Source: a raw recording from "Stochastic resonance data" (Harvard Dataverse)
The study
The authors combine perforated-patch current clamp with calcium imaging of isolated rabbit sinoatrial node (heart pacemaker) cells, and inject sine-wave or noise currents of different amplitudes to examine whether stochastic resonance (noise altering a system's response to weak signals) has a role in these cells.

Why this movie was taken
It is one of forty noise recordings, not selected for what it shows; some may be repeat trials on one cell. No stimulus 0-10 s (frames 1-200, its own baseline); 12.5 pA white-noise current through the pipette 10-20 s (201-400); none 20-30 s (401-600). No drug is listed. Left: calcium indicator fluorescence (dye not recorded), grey, fixed contrast. Right: same field as smoothed dF/F, black 0 to white 0.86, relative to each pixel's slowly varying 25th percentile; movement or focus shifts also show. Each 50 ms frame averages 5 camera frames (100/s, inferred), binned 3x3. Possible temporal filtering by depositors. Pixel size unknown; voltage not shown. Other cells or debris may be in view; straight steps or grids are probably camera artefacts.

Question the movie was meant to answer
Does calcium activity differ before, during and after the noise current, and if so, when and where?

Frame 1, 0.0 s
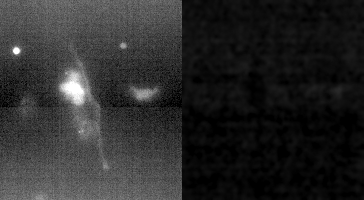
The elongated cell with thin, tapering ends is probably the isolated rabbit sinoatrial node cell under study. A very bright, compact body lies against its middle and could be a thick or calcium-loaded part of the same cell, or a second, rounded or damaged cell; one frame cannot decide. The separate bright bodies nearby are probably debris or other cells.

In spontaneously beating node cells, ryanodine receptors in the sarcoplasmic reticulum release small local puffs of calcium late in diastole. The sodium-calcium exchanger extrudes that calcium, carrying inward current that, together with the funny current and calcium channels, brings the membrane to threshold. L-type channels then open and trigger a cell-wide calcium transient, and SERCA refills the store. Some isolated node cells never reach threshold and show only local releases. Noise current through the pipette, due at 10 s, tests whether random voltage fluctuations can help such weak signals to cross threshold, or alter an existing rhythm.

At this moment the cell shows no calcium rise above its own baseline: dF/F is near zero along its whole length, with no local release standing out. That fits either a silent cell or a pause between beats. The intense resting fluorescence of the central body is not evidence of activity, since dye amount and thickness also set it.

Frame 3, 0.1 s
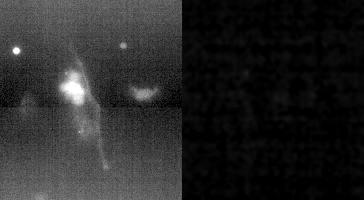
The cell stays at its resting calcium level over this first tenth of a second: dF/F remains near zero along both tapering ends, across the central body and in the dimmer region below it, and no local release or spreading transient appears. The faint mottling that shifts from frame to frame is just as strong over empty background as over the cell, so it is camera noise rather than ryanodine receptor activity.

The cell's outline also holds still, so there is no contraction to suggest a beat missed by the dye signal. A tenth of a second is shorter than the usual pause between beats in rabbit node cells, which is typically a few tenths of a second, so this quiet still cannot separate a silent cell from one in diastole. Releases too small or brief to survive the averaging and smoothing could also be missed.

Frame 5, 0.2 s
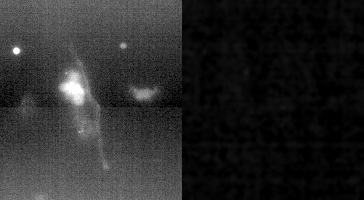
The cell remains at resting calcium: dF/F stays near zero along both tapering ends and the central body, and the outline does not shorten. Neither a cell-wide transient nor a clear local release has appeared in the first 0.2 s, which still fits either late diastole or a cell that is not firing.

One faint spot on the upper edge of the central body, over a small bright grain, stays in the same place across these frames while the surrounding noise shifts. It is barely above that noise, and it dims rather than growing or spreading. Ryanodine receptor releases in node cells usually rise and fade within tens of milliseconds, so a weak, lingering signal is more probably a slight drift of the grain against its baseline, though a small sustained leak of stored calcium cannot be excluded. It does not count as an event, but this site is worth watching.

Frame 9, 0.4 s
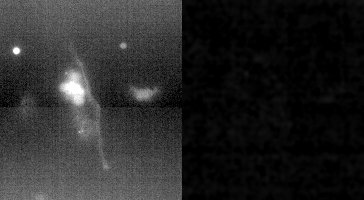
The elongated cell stays at resting calcium, with no transient or shortening, but the separate crescent-shaped body beside it probably releases a little calcium. At about 0.3 s a small spot of raised dF/F appears near the body's middle. One frame later it is broader and fainter across the body, and by 0.4 s only a trace remains near its lower edge. Abrupt onset, widening and loss within about 0.1 s suit a cluster of ryanodine receptors opening, with calcium then diffusing or briefly recruiting neighbours before SERCA and the sodium-calcium exchanger remove it.

The crescent is therefore more likely a living cell or cell fragment than debris, although one weak event cannot exclude a slight movement. It does not appear joined to the elongated cell, so this release is not evidence that the elongated cell is active.

The grain on the central body still lingers faintly without spreading, which continues to argue against a discrete release there.

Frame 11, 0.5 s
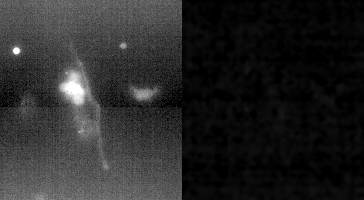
The crescent-shaped body has returned to its resting calcium level: the last trace of raised dF/F at its lower edge has sunk into the background flicker, and no second release follows. The whole episode, from about 0.3 s to less than 0.5 s, is brief enough for a local release cleared by SERCA and the sodium-calcium exchanger, but it was so weak that a single occurrence remains only a probable event.

The elongated cell is still at rest, with no cell-wide transient, local release or shortening. The grain on the central body no longer stands out from the noise either, so nothing supports a sustained calcium leak there.

Half a second without a transient is longer than the usual cycle of a warm, regularly beating rabbit node cell, which is roughly 0.3 to 0.5 s. This begins to favour a slow or silent cell, though cooler recording conditions could also lengthen the pause.

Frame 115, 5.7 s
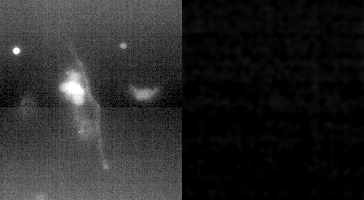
The crescent-shaped body keeps releasing calcium locally, well before any noise current, so this activity is spontaneous. Since 0.5 s it has done so about ten times, roughly twice a second and irregularly, with the latest release around 5.3 s. There dF/F rises at a small spot just off its middle; by 5.4 s it is stronger and a second, weaker focus has appeared toward one horn. It then shrinks, lingers as a faint patch and is gone by 5.6 s. Similar sites, rapid rises and an unmoved outline make ryanodine receptor release likelier than movement, and equal areas of empty background show nothing like it, so this is probably living material. The second focus could mean neighbouring receptor clusters were recruited, or that calcium spread by diffusion.

The elongated cell fires no beat in the whole interval, so it is silent rather than merely between beats. Its one probable change is a very faint rise along most of its length at about 3.8 s, lasting some 0.15 s and only just above the noise. This may be a small subthreshold depolarisation or several weak releases blurred together; it recruits no cell-wide transient. A faint one-frame smudge near the bend is too weak to call a release.

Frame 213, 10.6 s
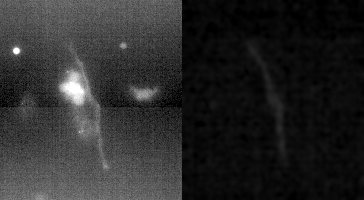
The elongated cell now raises calcium along its whole length, its first cell-wide transient in the recording. It fires no beat through the rest of the baseline and is quiet at 10.5 s. Then dF/F appears faintly along most of the strand and strengthens from tip to tip within about 0.1 s, still rising. With no travelling front resolved, this fits an action potential opening L-type channels, with ryanodine receptors amplifying the entry, better than a slow calcium wave. The strand holds its position, so movement is a less likely cause.

This comes about 0.6 s into the noise current, after ten seconds without a beat. The timing makes it plausible that the noise pushed the membrane to threshold, but one beat cannot show that.

The bright central body does not share the rise, so it is probably a separate cell or damaged material, though strong resting fluorescence could hide a small change. The crescent has gone on releasing calcium locally since 5.7 s, strongly at about 7.9 and 9.4 s, and again at 10.4 s before the strand responds. Because this began long before the current, it argues against crediting the noise.

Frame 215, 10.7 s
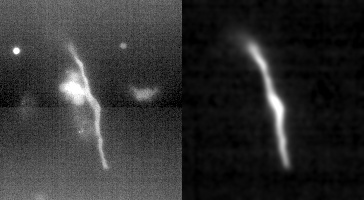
The elongated cell's calcium transient surges along its full length, from a weak rise to near the top of the dF/F display at the bend, in about 0.1 s. Both arms and the bend strengthen together, supporting an action potential: L-type channels open almost simultaneously along the membrane, and ryanodine receptors release stored calcium to amplify the entry. A wave passing from receptor to receptor should leave one end lagging, though a very fast one would be unresolved. The faint initial rise could be late-diastolic release, but temporal filtering could also smear the upstroke backward.

The bend is brightest probably because the cell is thicker there and less diluted by background, so it need not be the initiation site. The strand does not visibly shorten, and no decline has begun. The crescent and central body show no matching rise, so the response is confined to the strand. Whether the noise triggered it remains open.

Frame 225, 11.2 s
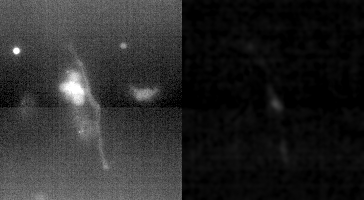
The elongated cell clears its calcium transient and is almost back to rest within about half a second of the peak, as expected after an action potential when L-type channels and ryanodine receptors close and SERCA and the sodium-calcium exchanger remove calcium. The decline is uneven: dF/F eases slightly by 10.8 s, holds high to about 10.9 s, then falls steeply along both arms, leaving only traces by 11.1 s. The shoulder may reflect continued calcium entry or release balancing removal, for instance during a long action potential plateau, though temporal filtering could smooth its shape.

The arms fall together, which again favours an electrically synchronised beat over a wave. The bend clears last, shrinking to a compact spot that is still faint at 11.2 s. This could be the nucleus, where calcium falls more slowly than in the cytosol in rat ventricular cells [PMC6373492], or simply a thicker region with less membrane per volume; lingering local release is also possible.

No second beat follows yet, although a faint patch reappears near the end of the lower arm at 11.2 s. Neither the crescent nor the central body responds.

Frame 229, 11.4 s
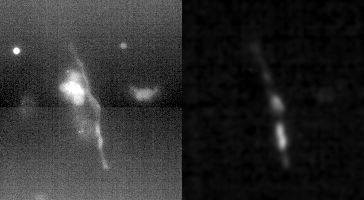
The elongated cell starts releasing calcium again about 0.6 s after its beat, but now locally, from several places, rather than all at once. Near the far end of the lower arm, a focus brightens by 11.3 s. It then spreads both toward the tip and toward the bend, and by 11.4 s the strongest signal has moved up the arm while the tip fades. A weaker focus at the opposite tip extends inward, and the bend brightens separately. This staggered spread fits ryanodine receptor clusters recruiting neighbours by calcium-induced calcium release, probably because SERCA has refilled the store and the receptors have recovered. The contrast supports reading the previous transient as an electrically synchronised beat.

The extruded calcium could depolarise the membrane through the sodium-calcium exchanger, but no cell-wide upstroke has followed yet. Noise-driven voltage changes might have helped the release; this cannot be separated from spontaneous or post-beat release. The crescent flickers with its own weak local releases, while the central body stays quiet.

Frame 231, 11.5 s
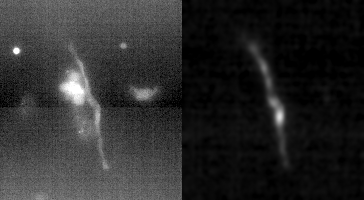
The elongated cell's local releases now spread and join up, but it still does not fire a synchronised beat. The lower-arm release moves toward the bend, fading behind itself, while the bend's own release extends down to meet it. By 11.5 s the strongest dF/F lies just below the bend, in what was a quiet gap at 11.4 s. This fits two calcium waves converging, with ryanodine receptors in the gap recruited from both sides. If so, they should die out there, because the receptors behind each front are refractory and the local store is partly empty.

Calcium also rises along the upper arm, from near the tip inward until it almost joins the bend. The lower arm dims meanwhile, which argues against an action potential, since L-type channel opening should raise calcium in both arms together. Sodium-calcium exchange could still be depolarising the membrane, but voltage is not shown, so any role for the noise remains open.

The crescent's weak release fades, and the central body stays quiet.

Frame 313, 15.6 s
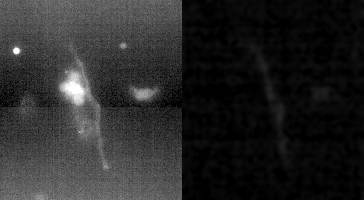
The elongated cell now shows a weak calcium rise along its whole length, still during the noise current, and it is one of a series rather than the first. The earlier waves died away by about 11.7 s after meeting near the bend. The bend then released calcium again at 11.9 to 12.0 s, and faint rises spanning most of the strand followed at about 12.3, 13.1, 13.7, 14.0 and 14.7 s. Even the larger ones reach only about an eighth of the 10.7 s beat.

These events look mixed in origin. The 12.3 s rise is beaded, with separate bright points along the cell, and the 14.0 s rise is strongest at the bend, which suits several ryanodine receptor clusters opening close together. The present rise is near zero through 15.4 s, patchy at 15.5 s, and by 15.6 s almost even along both arms and the bend. With no travelling focus, it could be a subthreshold depolarisation opening a few L-type channels, or many small releases blurred together.

The cell is therefore restless but fails to cross threshold, although noise is still flowing. The noise might be prompting these rises, or the first beat might have loaded the store and left it leaky; without voltage that is a guess.

The crescent keeps releasing calcium, including at 15.3 and 15.5 s. This repeats its baseline behaviour, so the near-coincidence with the strand is probably chance.

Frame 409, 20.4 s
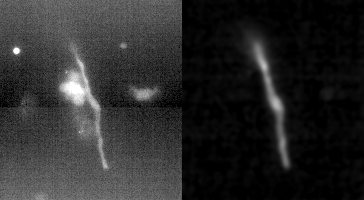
The elongated cell has switched from weak, failed rises to rapid beating, and the switch came before the noise ended. The 15.6 s rise faded at once, a similar one passed at 16.0 s, and the strand was then almost silent until a cell-wide transient peaked at 18.7 s. Further beats peak at about 19.4, 19.9 and 20.3 s, the last after the scheduled end of the noise. That one did not need concurrent current, though lasting effects of the noise remain possible.

The way beats begin also changes. At 18.7 s the whole strand rises together with no leading focus, and the transient is long, as at 10.7 s. At 19.3 s foci in the lower arm, bend and upper tip light just before the strand fills. The bend alone leads the 19.9 s beat, and before 20.3 s it starts a release at 20.1 s, strengthens and is joined by the lower arm. This fits the calcium side of pacemaking: a store refilled by each beat probably releases earlier, and sodium-calcium exchange turns that release into depolarising current. Because the bend grows rather than merely clearing late, it is an active release site here, not just a thick region or nucleus.

The strand shifts slightly at the later peaks, probably a twitch. By 20.4 s calcium is falling again. One post-noise beat cannot show whether the rhythm will last.

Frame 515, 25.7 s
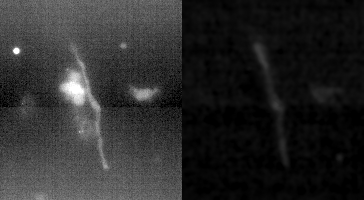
The elongated cell still fires cell-wide calcium transients more than 5 s after the noise ended, so its beating does not need concurrent current. Since 20.4 s it has beaten without a missed cycle, eleven times at intervals of about 0.40 to 0.55 s, close to the rate of warm isolated rabbit node cells [PMC3695077].

Local release precedes many of these beats, but not always from one place. The bend leads most often, while the lower arm leads at about 23.6 s and the upper tip at about 24.9 s. Before the 25.5 s beat a small spot lights in the lower arm for one frame at 25.3 s and fades; the bend then brightens with a second focus in the lower arm, and one frame later the whole strand is near maximal. The leads, up to about 0.08 s, could be late-diastolic release driving sodium-calcium exchange, or sometimes the uneven start of an action potential.

Calcium falls within about 0.2 s, faster than after the 10.7 s beat and without its shoulder, so SERCA uptake may be faster or the action potential briefer. It does not quite return to its old resting level: fluorescence between beats stays above the pre-noise value by roughly a tenth of the transient, which dF/F hides because its own baseline follows. Frequent beating is probably leaving too little time to clear all the calcium. The strand straightens at the peak and re-bends, probably a twitch.

The crescent again releases locally, out of step with the strand. Lasting noise effects and spontaneous drift remain inseparable.

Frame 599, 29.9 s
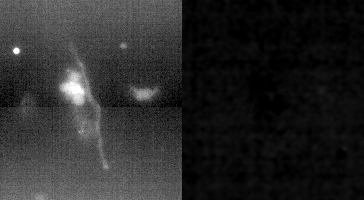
The elongated cell has stopped beating, and its rhythm breaks down into local calcium release before it falls quiet. Beats continue at 26.0 and 26.5 s, and the last cell-wide transient peaks at 27.0 s. The bend then releases alone at about 27.3 s without triggering a beat. At 27.5 s release in the lower arm moves toward the bend, and from 27.7 s a compact wave sets out from near the upper tip, crossing more than a quarter of the cell in 0.25 s before meeting new release at the bend at 28.0 s. Such slow travel, against a beat that fills the strand in one or two frames, fits ryanodine receptor clusters recruiting their neighbours rather than an action potential.

Smaller releases follow in the lower arm at about 28.8 s and just below the bend at 29.3 s. A last small spot lights at the bend for one frame at 29.5 s and does not spread, and the strand is otherwise quiet to 29.9 s. The store therefore still releases calcium after firing stops, but too little, or with too weak a sodium-calcium exchange current, to bring the membrane to threshold. Failure of the membrane to respond is equally possible, since voltage is not shown.

The crescent still releases calcium locally, most clearly near 29.4 s, and the central body stays quiet.

Cell-wide beats thus appear during and after the noise but not in the ten seconds before. Lasting noise effects cannot be separated from a spontaneous burst.

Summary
The elongated cell, probably a sinoatrial node cell, passes from silence through one isolated beat into a long run of beating, then fails into local release. In such cells, ryanodine receptor releases drive sodium-calcium exchange, which helps bring the membrane to threshold; L-type channels then trigger a cell-wide transient. Along its whole length it shows no beat from 0 to 10 s, only one barely detectable rise at 3.8 s. The first beat peaks at 10.7 s, followed by converging local waves at 11.2–11.5 s and a series of faint whole-length rises until 16.0 s, none of which becomes a beat. After near-silence, beating resumes at 18.7 s, before the noise ends, and continues at intervals of about 0.4–0.65 s until 27.0 s. Local releases and a slow wave follow, and the cell is quiet by 29.9 s. The crescent releases calcium locally about twice a second in all three periods, out of step with the cell; the central body stays quiet.

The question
Partly answered. Activity differs clearly between periods: no beats at baseline, four during noise (10.7, 18.7, 19.4 and 19.9 s), and fifteen afterwards, from 20.3 to 27.0 s, before failing. The strongest activity is therefore after the noise, not during it. The first beat, 0.7 s into the current, and the faint rises that follow suggest the noise may have helped the cell toward threshold. The near-silence from 16 to 18.6 s with noise still flowing, and the later beating without it, argue against simple dependence on concurrent noise. Two other recordings in this dataset show slow, irregular beating before their noise began, so intermittent firing needs no noise. One trial without voltage cannot separate a lasting noise effect from spontaneous bursting, nor show stochastic resonance, which needs several noise amplitudes.

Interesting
1. The transients at 10.7 and 18.7 s, both after long quiet, last longer at half height (about 0.25 s against 0.15–0.2 s) yet are smaller than those in the train, and have no leading focus. A longer action potential with less store release would fit better than a fuller store. I am fairly sure of the difference, less of its cause, because dye fluorescence is uncalibrated. Test with paced pauses, voltage recording and caffeine-measured store load.

2. During the train, fluorescence between beats stays above the pre-noise level by roughly a tenth of each transient, and it remains slightly raised when beating stops. After the last beat come a bend release, waves in both arms and smaller spots (27.3–29.5 s), so release continued when membrane firing apparently failed. Calcium loading, store depletion or weakened calcium-voltage coupling could contribute; a slight change of shape or focus could also raise the fluorescence. Test with simultaneous voltage and calcium, blocking sodium-calcium exchange or altering SERCA.

3. Local release leads many beats in the train, most often at the bend but sometimes in the lower arm or at the upper tip, so there are preferred sites but no fixed one. Leads shorter than one 0.05 s frame are uncertain, and thickness could bias detection. Test by mapping many onsets at full camera rate, then staining ryanodine receptors, L-type channels and the exchanger in the same cell.

